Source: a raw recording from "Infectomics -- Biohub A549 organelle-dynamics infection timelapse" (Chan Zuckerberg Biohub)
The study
Live A549 human lung adenocarcinoma cells carrying fluorescent organelle reporters are filmed in 3D on Mantis, a label-free and light-sheet microscope, uninfected or infected with Zika or Dengue virus. With this marker, uninfected and Dengue (MOI 5) fields were filmed.

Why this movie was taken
It is one of eight uninfected control fields (no virus or vehicle added), from well B3; fields of one well can overlap. Top panel: fluorescence, green = TOMM20 (mitochondria), magenta = mCherry viral infection sensor. From general knowledge, not the record, such sensors are anchored in the endoplasmic reticulum and move into the nucleus once cut by the viral protease. Bottom panel: label-free phase of the same field, one plane. 125 frames, 10 min apart, 4 to 24.67 h after the plate's other wells were infected; 0.185 µm per pixel. Green was not recorded in frames 98, 100, 102, 104, 106-125, nor magenta in 98, 100, 102-125; black there is missing data. Fluorescence is a projection that may not span the cells' depth, at gamma 0.7 and fixed contrast; bright parts can saturate. Bleaching, drift and focus are uncorrected. Nobody chose this field for what it shows; it may be uneventful.

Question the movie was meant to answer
Without virus, how do the cells, their mitochondria and the sensor signal look and behave over these hours?

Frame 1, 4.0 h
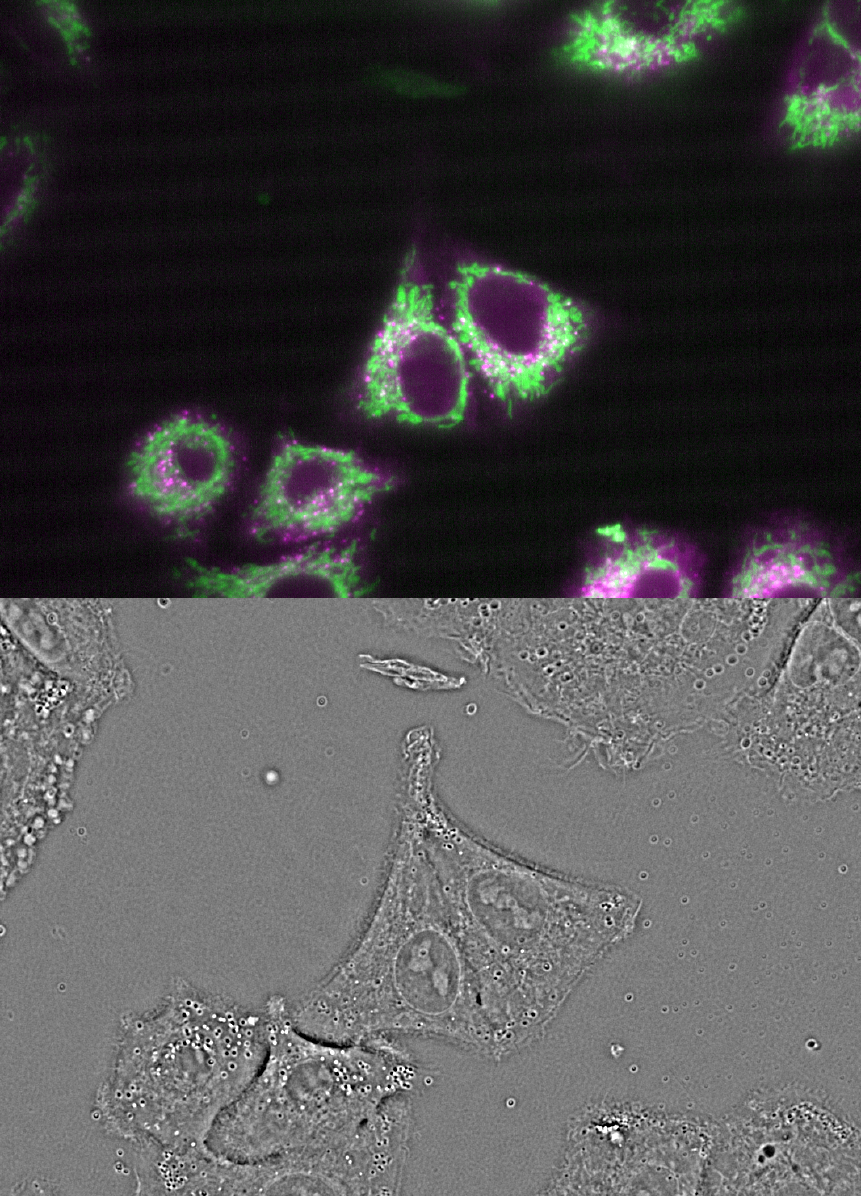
These A549 lung adenocarcinoma cells grow as small adherent groups with bare substrate between them. TOMM20 is a receptor of the outer-membrane import complex that admits nuclear-encoded proteins, so it outlines the mitochondria, whose shape reflects fission, fusion and transport along microtubules. The sensor should stay on the ER and reach the nucleus only once a viral protease cuts it. With no virus here, the field tests how much both signals change through growth, movement and imaging alone.

At the start the cells are in interphase and look healthy: the central pair are well spread, with smooth nuclear outlines and prominent nucleoli in phase, as expected of cells actively making ribosomes. Their mitochondria form short tubules and rods packed around the nucleus, leaving much of the thin lamella sparsely occupied. The pair also extend into a narrow process, either a protrusion or a retracting tail; one frame cannot tell which.

The sensor is not confined to an ER-like pattern. It forms bright juxtanuclear puncta, possibly mCherry accumulating in lysosomes, which it survives well in other cells. A dim, even signal also fills the nuclei, so without infection the baseline is not zero, though light from above or below the nucleus may contribute. Dark-rimmed granules in several cells are probably lipid droplets or vesicles.

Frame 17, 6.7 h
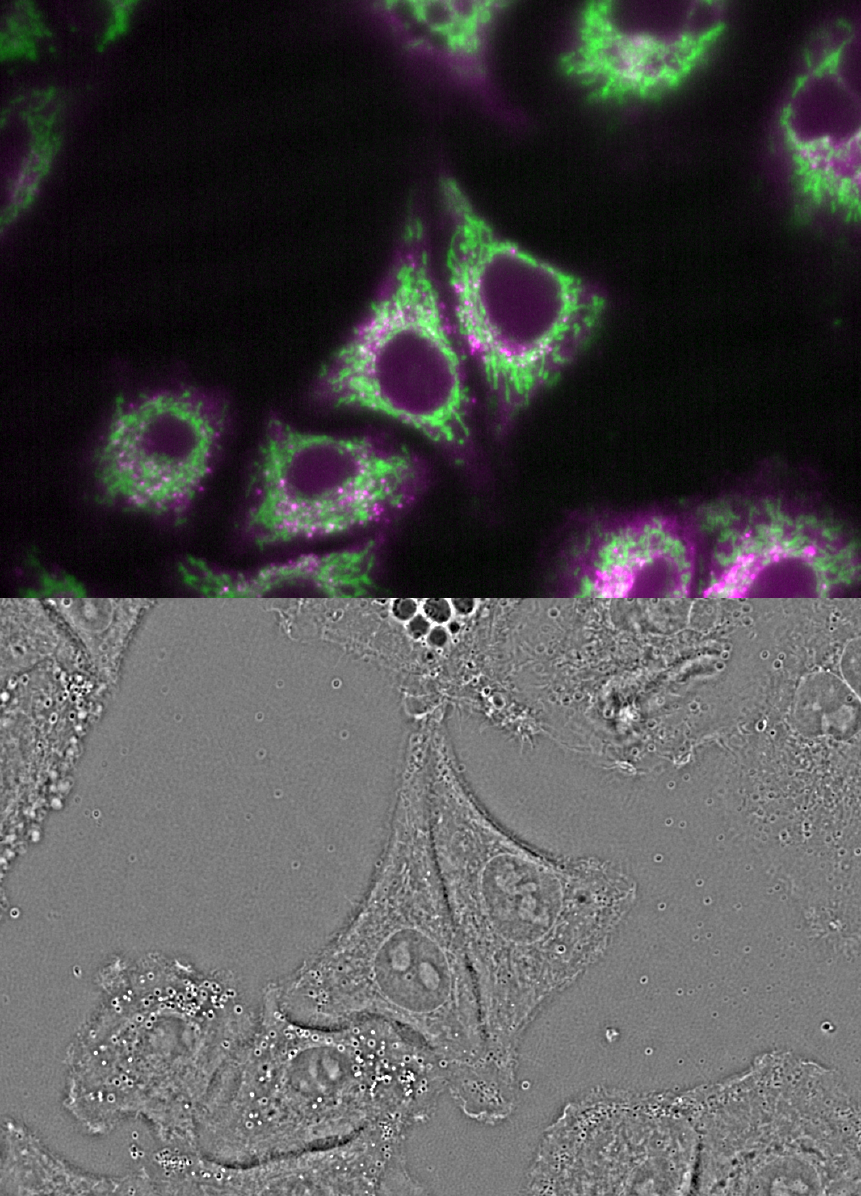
The central pair are stretching and repositioning while staying attached, so the process is not simply a retracting tail: its tip has held almost the same place. The right-hand cell has lengthened along its neighbour into this process, and the seam between them has become a continuous, sharply contrasted border. Both also spread a small lamella at the opposite end, probably by actin-driven protrusion.

Mitochondria follow this change, with tubules reaching toward the tapering ends and lying more along the cell axis. Transport along microtubules, which probably line up with the stretched cell, would explain it; the perinuclear crowd remains.

A neighbour has moved in from above and now meets the tip of the process. It carries a cluster of large round vesicles, and its TOMM20 signal has matching gaps, so these bodies, perhaps swollen vacuoles or large lipid droplets, displace mitochondria without any virus.

The sensor stays punctate around the nuclei, with no clear nuclear rise.

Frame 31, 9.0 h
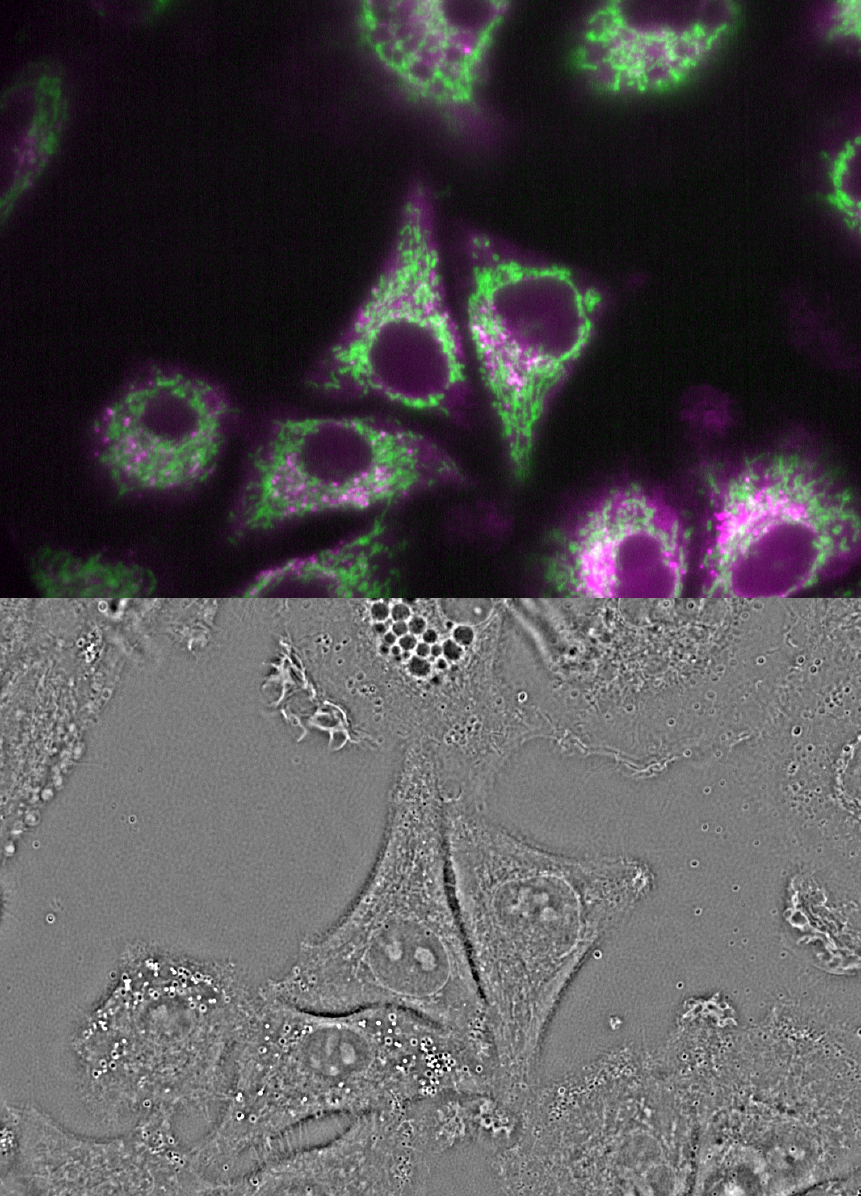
The right-hand cell of the pair has reversed its reach. It lets go of the shared process between about 7.0 and 7.5 h, its upper corner drawing back, then lengthens a tapered end toward the cells below. The left cell keeps its hold on the vesicle-laden neighbour, so the earlier stretching was temporary for one partner and stable for the other. Release of old adhesions with actomyosin contraction probably drives the withdrawal.

The right-hand cell's mitochondria leave the withdrawn corner and gather beside and below the nucleus. Tubules enter the lower taper by 7.5 h, pull back around 8.2 h, and fill it again by 9.0 h, so their distribution keeps pace with changing cell shape.

Neighbours raise folded, short-lived ruffles, a sign of active actin assembly. Some carry dim sensor signal without TOMM20, which suggests that part of the mCherry is soluble or at the plasma membrane, as ER is usually sparse in ruffles. Soluble mCherry would also help explain the nuclear baseline, which shows no clear rise.

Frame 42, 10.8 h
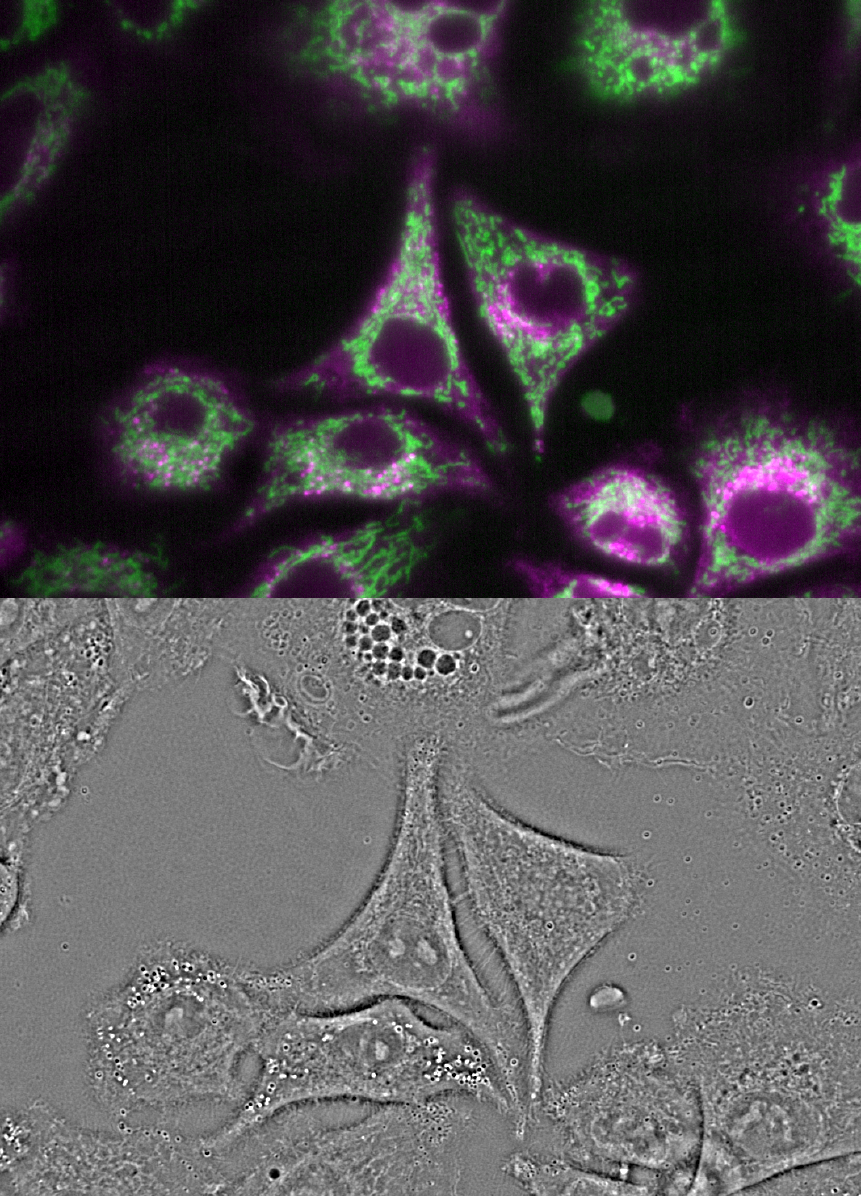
One sensor-bright cell at the lower edge goes through mitosis, so these control cells are cycling. It still has an interphase-like nucleus at 9.7 h, rounds by 10.0 h, elongates by 10.2 h, and by 10.5 h one daughter is flattening, with its probable sister at the field edge. At 10.0 h mitochondria and sensor puncta surround an organelle-poor centre, probably the chromosomes and spindle, so both daughters can inherit them. By 10.8 h the visible daughter has a small, irregular nucleus with mCherry signal. Soluble mCherry caught or re-imported as the envelope re-forms could explain it, a virus-free source of nuclear signal.

The right-hand cell of the pair shortens its lower taper until about 9.7 h, then re-extends it, followed by mitochondria. By 10.8 h its edges turn concave, fine strands bridge a gap to its partner, and its nucleoli are no longer visible in phase. It is probably contracting and thickening, lifting the nucleus out of the plane; early mitotic entry is possible but unproven.

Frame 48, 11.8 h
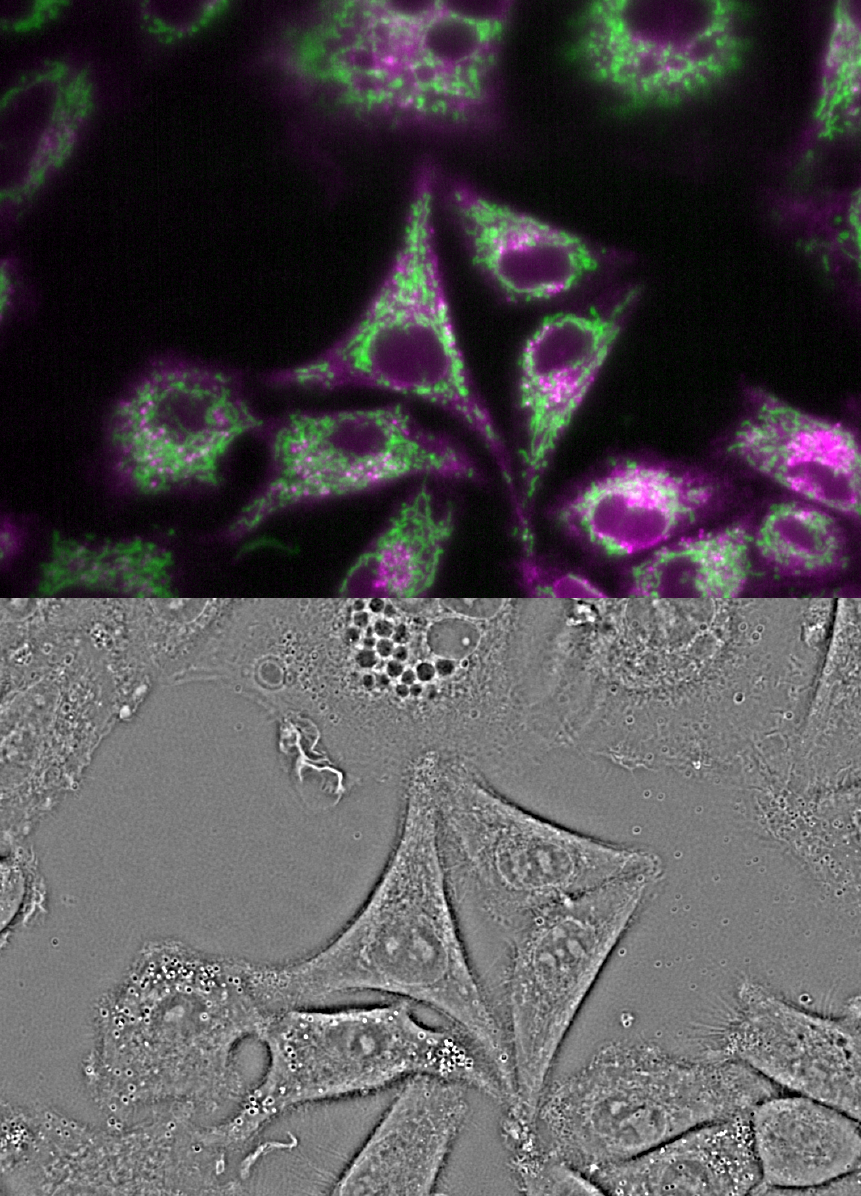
The right-hand cell of the pair divides, so its concave edges and lost nucleoli at 10.8 h were mitotic entry, not just the thickening I favoured. By 11.0 h it has rounded, leaving retraction fibres; at 11.2 h mitochondria and sensor puncta still ring a narrow clear bar, probably the metaphase plate. By 11.3 h two daughters have separated across that bar. They spread back to the mother's former corners, probably guided by those fibres, and have nucleoli again by 11.8 h.

Its mitochondria are short fragments while it is round and tubules again in the daughters, which fits the CDK1-driven, Drp1-dependent fission known from other cells. Both new nuclei carry dim mCherry, again without virus.

Two neighbours follow almost at once. The sensor-bright cell at lower right rounds by 11.3 h and has divided by 11.7 h. Its puncta already lie to one side when round, and one daughter ends up much brighter, so uneven organelle inheritance can create differences in sensor level between cells. The cell at the lower edge, below the granular cell beside the pair, has pulled in on retraction fibres by 11.2 h and re-extends as a narrow body by 11.5 h; it has probably divided too, with its sister outside the field.

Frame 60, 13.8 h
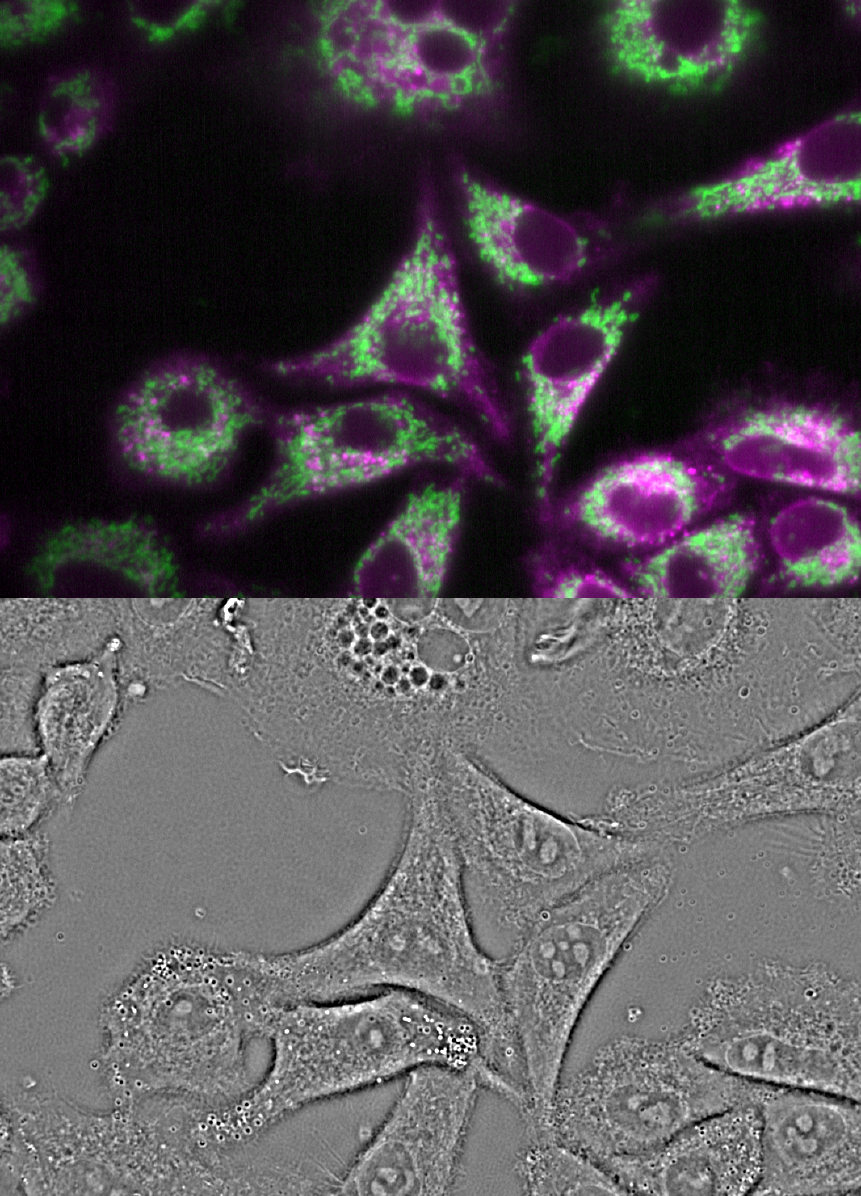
The new daughters are settling into interphase, and their organelles reorganise more than their outlines. Both keep their tapered shapes and clear nucleoli, yet the lower daughter's long tubules, which fill its taper at 12.2 h, have largely withdrawn toward the nucleus by 12.8 h, leaving sensor signal in the tip. Mitochondrial position therefore need not follow cell shape, as I suggested earlier; a shift toward minus-end transport is one possibility. The upper daughter gathers its mitochondria on one side of an enlarged nucleus.

Both daughters of the sensor-bright neighbour flatten. The dimmer one's nucleus widens and its mCherry becomes easier to see, probably through nuclear growth and thinner overlying cytoplasm, without excluding import.

At the left edge another cell rounds by 13.5 h and has probably divided by 13.8 h, so proliferation continues. At upper right, a cell advances behind a sensor-positive, TOMM20-poor front that nears the upper daughter by 13.5 h; mitochondria and nucleus follow, as in actin-led migration.

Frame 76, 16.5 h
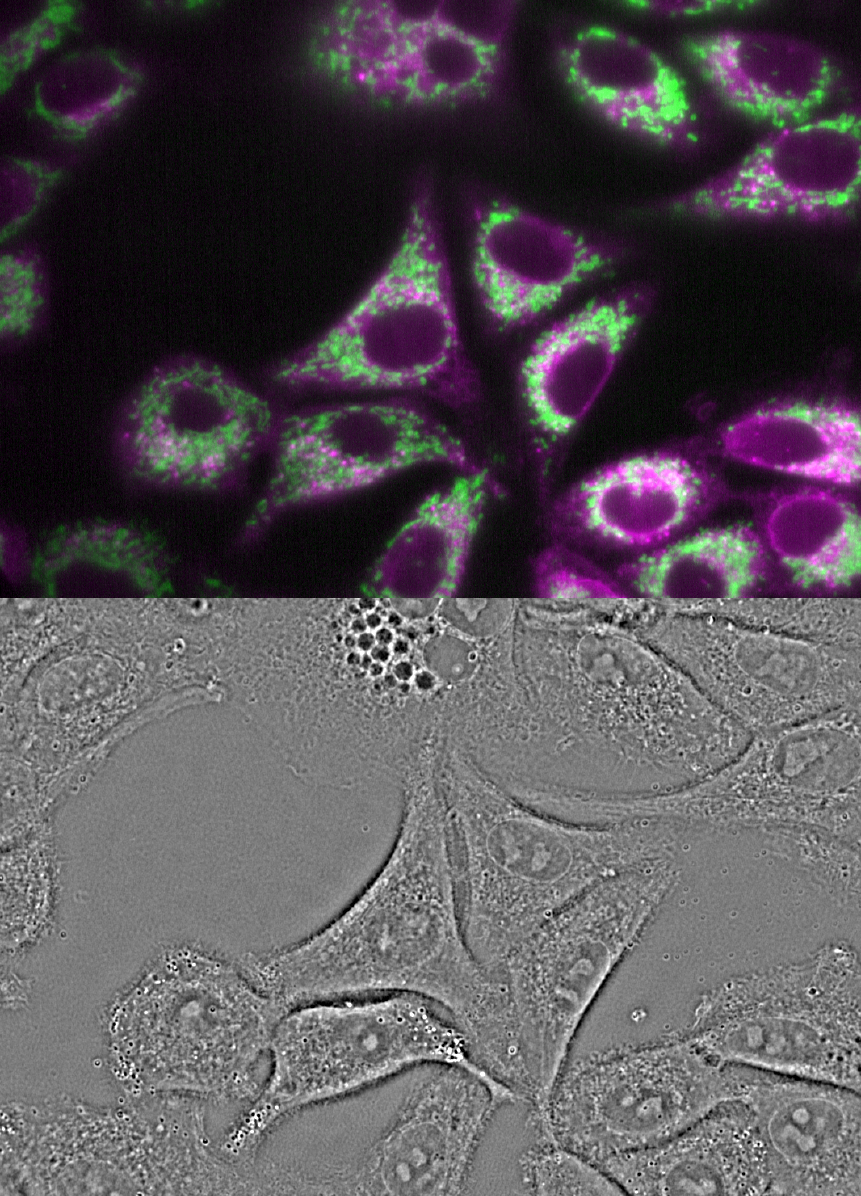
Another cell goes through mitosis, and its most violent-looking moment is harmless. The cell beside the vesicle-laden neighbour rounds on retraction fibres by 14.5 h, with its mitochondria in short pieces, and by 15.2 h it bristles with blebs while its sister shows at the top edge. By 15.7 h it is flat with a clear nucleus, so this is probably the cortical blebbing of mitotic exit rather than apoptosis. The cell to its right moved in from the edge before this division ended, so it is not the sister.

The left-edge daughter tells the same story more slowly: blebs cover its margin from 14.0 to about 15.7 h, yet by 16.5 h it is smooth and flat around a clear nucleus. How long daughters bleb therefore varies widely between cells.

The two central daughters keep growing, and the lower one's mitochondria gather into a perinuclear crescent. The migrating cell at upper right keeps its long process while most tubules retreat from it after about 15.7 h, again uncoupling mitochondrial position from outline.

mCherry now traces thin nuclear rims, which fits sensor in the nuclear envelope, continuous with ER. Nuclear interiors also look clearer in undivided cells, probably because fewer organelles overlie them or focus shifted, not through cleavage.

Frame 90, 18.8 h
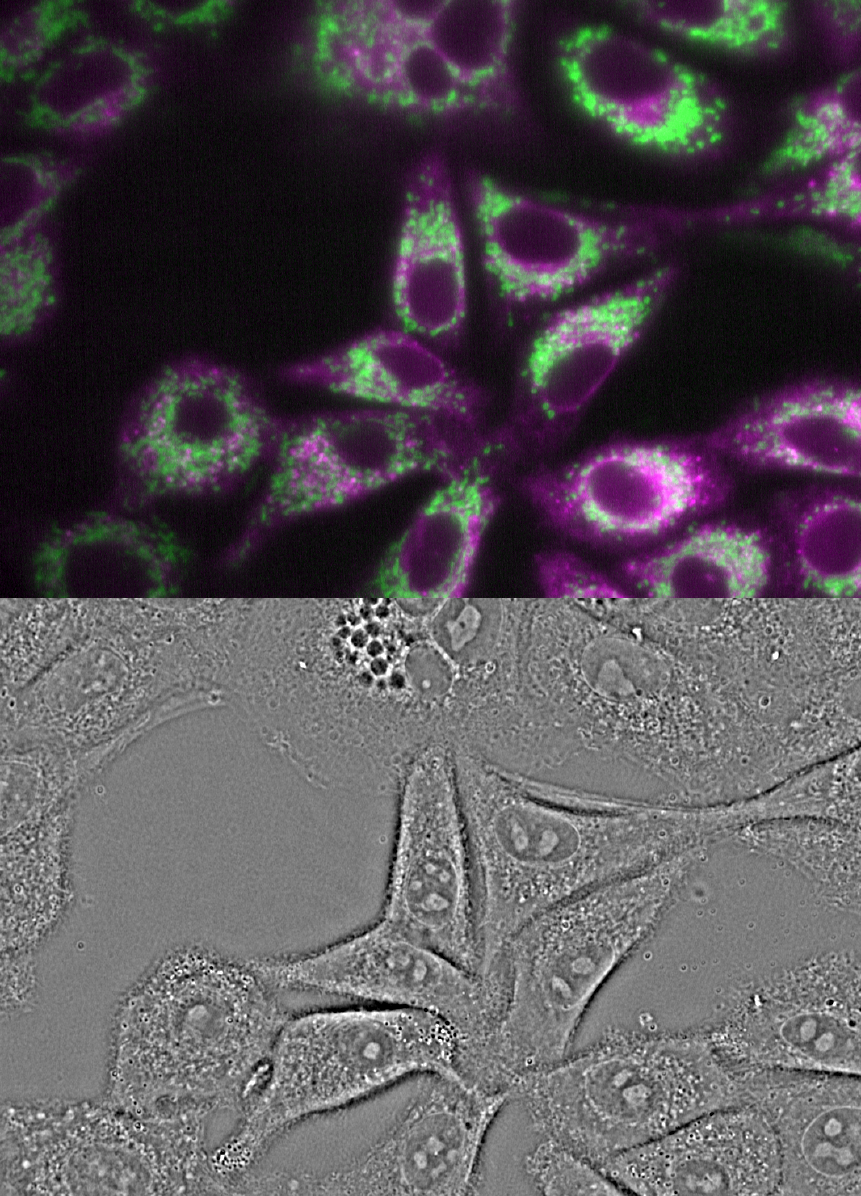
The left cell of the original pair now divides too, nearly six hours after its partner. By 16.8 h it has pulled its upper corner away from the vesicle-laden neighbour and contracted into a taut triangle, with its nuclear outline lost and mitochondria and sensor puncta scattered through the body. By 17.0 h it has rounded into a compact body on retraction fibres, and by 17.2 h it is two blebbing daughters joined at a narrow waist. Each then lengthens toward one of the mother's corners, the upper one reaching the neighbour again, probably along those fibres. By 18.8 h both are flatter, with nucleoli and larger nuclei, and mitochondria beside them. Their dim nuclear mCherry again resembles the virus-free background.

In the central daughters the mitochondria are changing form: from about 17 h many are short and rounded, some with dim centres, in place of the tubules of 11.8 h. TOMM20 marks the outer membrane, so swelling or curling would give this look.

At upper right, the migrating cell's body moves away while its process stays anchored near the upper central daughter and stretches into a thin tether. Distinct mitochondria line the tether again from about 17.3 h; blurred TOMM20 had remained there, so their earlier retreat was partial and reversible, consistent with two-way microtubule transport.

